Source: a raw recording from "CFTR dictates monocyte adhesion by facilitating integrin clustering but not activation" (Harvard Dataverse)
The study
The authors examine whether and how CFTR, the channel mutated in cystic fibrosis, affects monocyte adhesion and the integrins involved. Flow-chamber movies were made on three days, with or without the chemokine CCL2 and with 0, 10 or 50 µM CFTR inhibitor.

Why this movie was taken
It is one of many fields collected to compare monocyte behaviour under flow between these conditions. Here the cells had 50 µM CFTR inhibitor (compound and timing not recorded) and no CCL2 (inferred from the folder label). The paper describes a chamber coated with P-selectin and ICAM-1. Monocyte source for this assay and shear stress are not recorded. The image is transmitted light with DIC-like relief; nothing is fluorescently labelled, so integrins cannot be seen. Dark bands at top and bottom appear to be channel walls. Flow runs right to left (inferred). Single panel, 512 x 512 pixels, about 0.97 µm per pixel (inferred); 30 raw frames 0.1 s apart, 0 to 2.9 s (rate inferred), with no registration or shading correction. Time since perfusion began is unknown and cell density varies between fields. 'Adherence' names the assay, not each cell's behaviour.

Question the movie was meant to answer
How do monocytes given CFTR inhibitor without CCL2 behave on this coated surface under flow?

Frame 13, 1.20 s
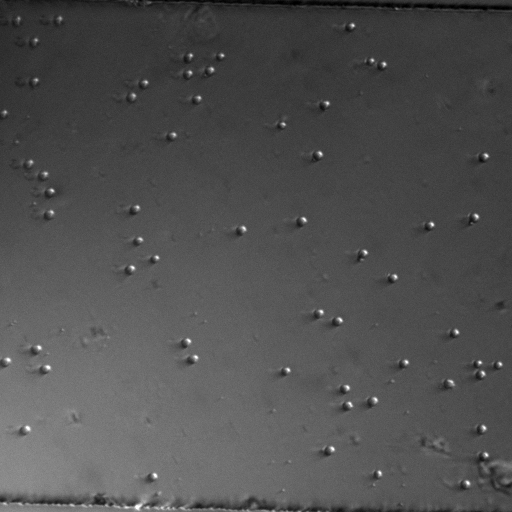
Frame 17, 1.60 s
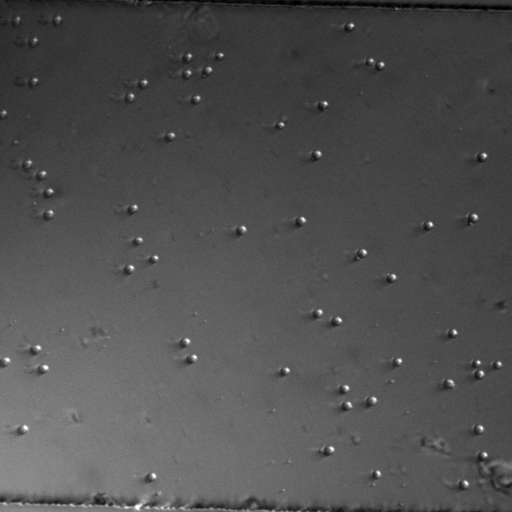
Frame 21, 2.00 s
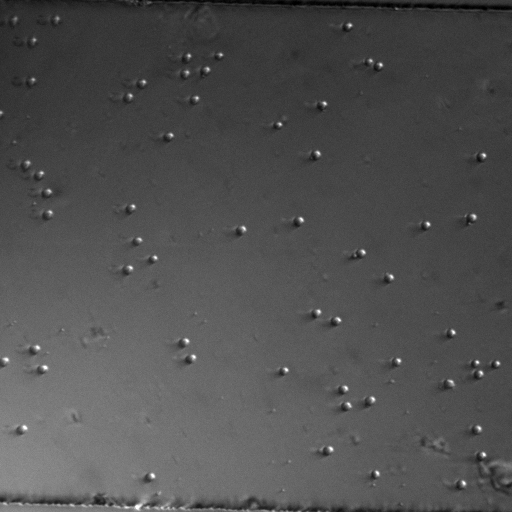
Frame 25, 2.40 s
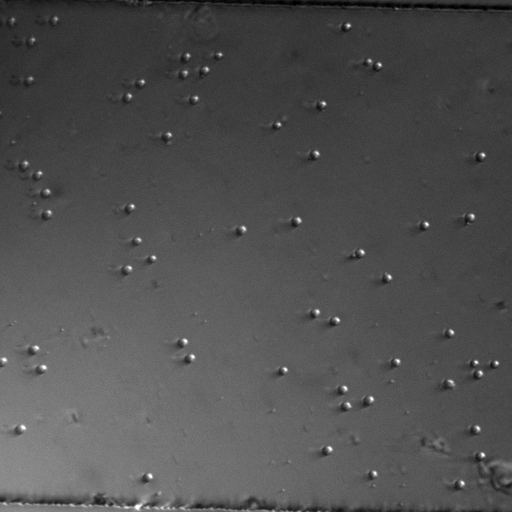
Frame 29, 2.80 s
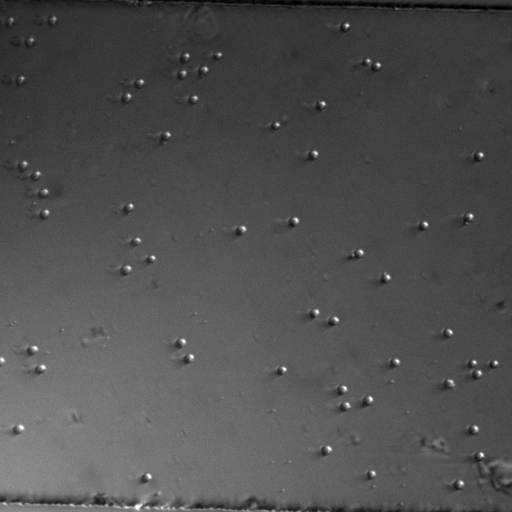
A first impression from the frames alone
After its slip, a monocyte is held more tightly than before. Frames: by eye on the close-ups, this cell advances about 4 µm in the first 1.2 s (3 to 4 µm/s), slips about 5 µm, then covers only about 1 to 2 µm from 2.0 to 2.9 s. The notes record the slip and the braking, but not that the later creep is slower than the original pace. The fastest trio cell follows a similar order: a fast run, then near-stall. Inference: the slip may do more than swap one tether for another. It could lengthen the tether and lower the force per bond, load catch bonds, recruit more PSGL-1, or bring in partly active β2 integrins without chemokine. A denser ligand spot or chance fluctuation could give the same order in so few cells.

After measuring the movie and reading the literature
One monocyte's slower creep after slipping is ordinary
One rolling monocyte did creep more slowly after a sudden slip than before it, but in six movies only 96 of 204 other slipping cells slowed afterwards, which is what chance gives; slips as large as this cell's were too few to settle.

A monocyte rolling on a selectin-coated surface is held by a few bonds at its rear. When some let go it lurches forward until others take the load. The first reader saw one monocyte lurch, then creep more slowly, and asked whether a slip leaves the cell better held.

First, what could not be tested. There is no integrin blockade or P-selectin-only surface, the clip lasts 2.9 s, and slips as large as this one are too few: even a 40% slowdown added by computer would not be detected in the 12 other cells with slips over 3 µm.

The observation, in one cell, is right. The cell rolls at 2.95 µm/s for 1.2 s, moves 6.1 µm in 0.3 s, then rolls at 1.77 µm/s from 2.0 to 2.9 s. Image correlation returns the same path and field-wide speed stays flat. But the cell was already accelerating before the slip, and three of its five moving neighbours also slowed over the same period.

The interpretation does not generalise. In six movies without CCL2, four with inhibitor and two without, 96 of 204 other cells were slower after a slip of at least 1 µm (p 0.44). Shuffling each cell's own steps predicts 50.1%, and tracks with no slip give 343 of 670. Adding a 40% slowdown to the same events gives 160 of 204, so the test can see such an effect. Windows placed later, for the later creep, give 53 of 114. Over 3 µm the count is 6 of 12, and 4 of 9 for still larger jumps. Falls as large as this cell's occur in 19-23% of cells with no marked slip.

Some counts lean the reader's way: 11 of 17 slips in this movie, including this cell, and 4 of 4 fast slips in one other field. Another leans against: after slips with a step over 8 µm/s, only 63 of 151 were slower. Neither pattern survives across definitions. The trio cell offered as a second example re-accelerates to 3.8 µm/s before the clip ends.

The best reading is ordinary jerky rolling; that bonds or tethers are exchanged is inference. The nearest work I opened, a review of neutrophil tethers (PMC8230032), already describes jumps on tether loss, load passing to other tethers and fluctuating speed. What remains new is a null count in monocytes. For this one cell, a better tether, a denser ligand spot and chance cannot be separated. The source paper could not be opened. I score it low.

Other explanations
1. The slip tightens the hold (longer tether, catch bonds, more PSGL-1). For: this cell's order and a speed that relaxes over about 0.3-0.5 s after slips. Against: 96 of 204 slower, equal to shuffles. General rule for slips of 1 µm or more: about 3%; for this one cell about 15%, untestable.
2. Beta2 integrin engaging ICAM-1 without chemokine. For: local sub-second activation by P-selectin in neutrophils. Against: no excess slowing; no label or blockade. About 5%.
3. Patchy ligand. Three of five moving neighbours slowed too, which a patch could give, but no other cell crossed the same ground, so untested. About 15% as a contributor.
4. Flow change, drift or tracking error. Population speed flat, most debris static, two tracking methods agree. Under 3%.
5. CFTR inhibitor. Two inhibitor-free fields also show no excess slowing (23/61, 27/52). Not supported; not a powered comparison.

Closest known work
Nearest: PMC8230032 (opened, passages), a review of neutrophil tethers: jerky rolling, jumps of about 2 µm on tether loss, load rebalanced on remaining tethers, tethers lowering bond force. Same: explains the slip and the varying pace. Differs: neutrophils; no before/after creep comparison in the passages read.
PMC4928115 (opened, passages): tether breaks give forward microjumps of mouse neutrophils on P-selectin, 6-10 dyn/cm2. Same: the jump. Differs: tethers labelled, known shear.
PMC9692129 (opened, passages): P-selectin activates beta2 integrin locally within sub-seconds. Same: candidate mechanism. Differs: reporters, no slip-aligned tracks.
PMC13685610 (opened, passages): integrin clustering and actin cortex; different question.
PMC7013535 (not opened; opening seen): catch-bond rolling theory.
What is left as new: only a null count in monocytes, of little interest.

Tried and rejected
Drift, flow decline and cap-shape error were checked. Slip definitions by step speed (8, 15, 30 µm/s; windows 4, 6, 9 steps) and by excess displacement (1, 2, 3 µm) were all tried; results scatter around no change, with the exceptions listed under best_explanation. One-per-cell test excluding the focal cell, later windows, no-slip controls, time-shuffles and injected slowdown were run. Large-jump linker: 9 usable events, no asymmetry. First crop missed the cell and was redone.
Could processing have made it? The frames are raw, unaveraged, single plane, with no repeated frames seen (frame differences steady). The 2.9 s excerpt does matter: it truncates paces before and after, and the trio example depends on where the clip starts and ends. Dense fields may hold some track swaps; tracks stepping back faster than 4 µm/s were dropped.

